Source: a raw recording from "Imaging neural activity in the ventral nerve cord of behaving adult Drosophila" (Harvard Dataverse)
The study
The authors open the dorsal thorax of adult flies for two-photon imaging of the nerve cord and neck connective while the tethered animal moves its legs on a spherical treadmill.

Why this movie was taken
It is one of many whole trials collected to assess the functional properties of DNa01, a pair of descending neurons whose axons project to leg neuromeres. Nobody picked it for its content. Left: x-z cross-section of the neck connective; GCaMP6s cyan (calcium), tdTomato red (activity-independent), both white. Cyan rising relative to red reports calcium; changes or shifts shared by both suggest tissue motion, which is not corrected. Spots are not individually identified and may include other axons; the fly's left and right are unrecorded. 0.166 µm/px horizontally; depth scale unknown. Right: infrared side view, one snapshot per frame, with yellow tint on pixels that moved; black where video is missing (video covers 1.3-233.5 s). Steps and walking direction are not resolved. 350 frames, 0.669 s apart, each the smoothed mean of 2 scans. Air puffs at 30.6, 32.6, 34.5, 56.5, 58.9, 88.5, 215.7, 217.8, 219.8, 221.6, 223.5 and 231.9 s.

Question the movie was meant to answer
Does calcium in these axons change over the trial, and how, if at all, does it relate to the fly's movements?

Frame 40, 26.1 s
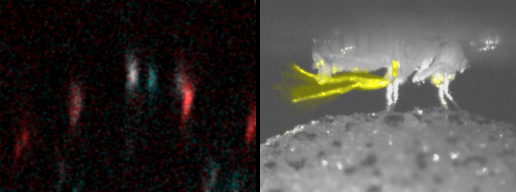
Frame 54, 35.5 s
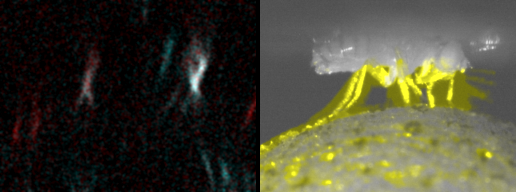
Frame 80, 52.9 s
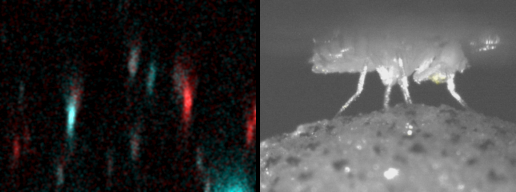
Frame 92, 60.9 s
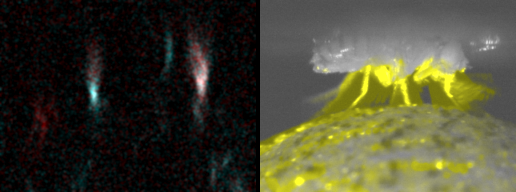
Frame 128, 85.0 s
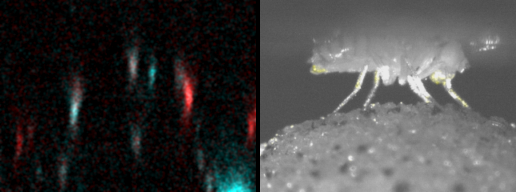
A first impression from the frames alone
The two large axons exchange the lead between bouts and can be strongly unequal during vigorous movement. At 220.1 s, after puffs, the legs and ball move strongly while GCaMP6s nearly matches tdTomato in the brighter axon and its partner is still mostly tdTomato. At 91-93 s and 139.8 s, also during strong movement, the partner is GCaMP6s-rich and the brighter axon lags. Shared connective motion or a fixed difference in expression cannot reverse the order. In other work DNa01 firing predicts turning (PMC12279373), so the lead could mark turn direction on top of a shared locomotor or arousal drive (inference). Puffs alone do not set the order: the brighter axon led after 30.6 and 215.7 s, but the partner led after 88.5 s.

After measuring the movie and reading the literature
Paired fly steering neurons swap lead with turning
Two matching nerve fibres that run from a fly's brain towards its legs take turns being more active, and changes in their balance tend to go with the fly's turning or sideways movement, as the authors of these recordings had already reported.

DNa01 is a pair of descending neurons, one per side, whose axons reach the leg neuromeres. The first reader saw the two large axons swap which was richer in calcium signal and suggested the lead could mark turning. The swap is real. The link to turning is partly supported here and is already the central DNa01 result of the source paper.

I measured each axon's GCaMP6s relative to its own tdTomato, following the red signal. At 220.1 s the image-right axon reads 0.88 against 0.40; at 93.0 s it reads 0.37 against 2.04. Raw colour favours image-left throughout, but after scaling each axon to its own range the order still reverses: right leads at 33-38 and 216-223 s, left at 46-57, 90-98 and 138-142 s. A second mask agrees, with right ahead in 18 of 20 and 0 of 38 frames respectively. Averaging two scans explains doubled outlines, not opposite ratio changes.

All three other movies show both axons rising with movement (axon-axon correlation 0.54-0.77 across the four) plus side-specific changes, though large imbalances are rarer there: 1.8-7.1% of frames against 14%. Those movies have no puffs, so puffs are not required.

The turning test is incomplete. Yaw is not cleanly separated from sideways rotation, fast walking is mostly untrackable, and left and right are unrecorded. Within those limits, the change in left-minus-right calcium follows yaw with the same sign in 4 of 4 movies from 3 flies (r = -0.35, -0.49, -0.25, -0.46); the sign agrees in 145 of 202 larger-yaw frames. Removing roll as well leaves -0.18, -0.15, -0.05 and -0.41. The lead itself, as opposed to its change, relates only weakly to smoothed yaw. I therefore claim a turn-or-sideways signal. Direction during the quoted episodes, and cause, remain untested.

The source paper measured ball rotation and reports that left and right A1 (DNa01) activities correlate only moderately (0.53 ± 0.17, 4 flies) and that one-sided events accompany sideways and yaw rotations to that side. Later recordings and imaging agree.

One leftover is not reported in the passages I read. In 4 of 13 pauses one axon stayed above its partner while the fly stood still, strongly in only one, at 52.2-57.5 s. That axon fell much faster in another pause. But the lingering side matched the sign of the next net yaw in only 2 of 4 cases, so a latent steering drive, as described for DNa02, is not supported.

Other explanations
1. Tissue motion, focus or scan averaging: about 0.03. Masks follow tdTomato, a second mask agrees, and imbalance persists in motionless frames.
2. Fixed expression or display difference: explains the raw image-left bias, not the reversals after per-axon scaling.
3. Different indicator kinetics or non-linearity in the two axons: about 0.05 as main cause. Opposite-order rises at 33-38 and 90-98 s argue against it; it could contribute to slow decay on the left.
4. Sideways stepping rather than turning: not excluded. Roll correlates about as well as yaw (-0.25 to -0.52) and absorbs much of the yaw relation in 3 of 4 movies. The source paper reports both components together.
5. Puff side or arousal: about 0.05 as main cause. Puffs precede both orders, and puff-free movies show imbalance too; puff side is unknown.
6. Spots are not DNa01: not excluded by the images; the line and the locomotor activity fit (inference).

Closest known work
PMC6197219 (opened), nearest: same dataset, same result, with measured ball rotations. This trial adds an example, nothing new in kind.
PMC12279373 (opened, passages): dual DNa01 recordings where rotational velocity follows the right-left difference; DNa01 hyperpolarises in stops in its example; DNa02 responds to lateralised odour while immobile ('latent steering drives'). Differs: electrophysiology; the pause effect is stimulus-evoked and shown for DNa02.
PMC12778575 (opened, passages): right-left DNa01 calcium difference linear with rotational velocity, 10 flies, walking frames; walking and stillness compared for the sum.
PMC9605690 (opened, passages): population imaging of descending neurons with ipsilateral enrichment of turn coding; cites the 2018 DNa01 asymmetry.
Left as possibly new: only one-sided calcium in spontaneous pauses, weakly supported.

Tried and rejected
Left-right level against leaky-integrated yaw: weak (-0.05 to -0.27), partly because untracked frames were set to zero. Partial correlation without roll looked strong (-0.38, -0.45, -0.27, -0.47), but adding roll cut it to -0.18, -0.15, -0.05, -0.41, so I dropped the claim that yaw itself is isolated. Yaw in individual quoted windows: too sparse. Next-turn prediction after one-sided pauses: 2 of 4, no support. First script failed on an import. Two searches for one-sided DNa01 activity in pauses found no direct report, which is not proof of absence.

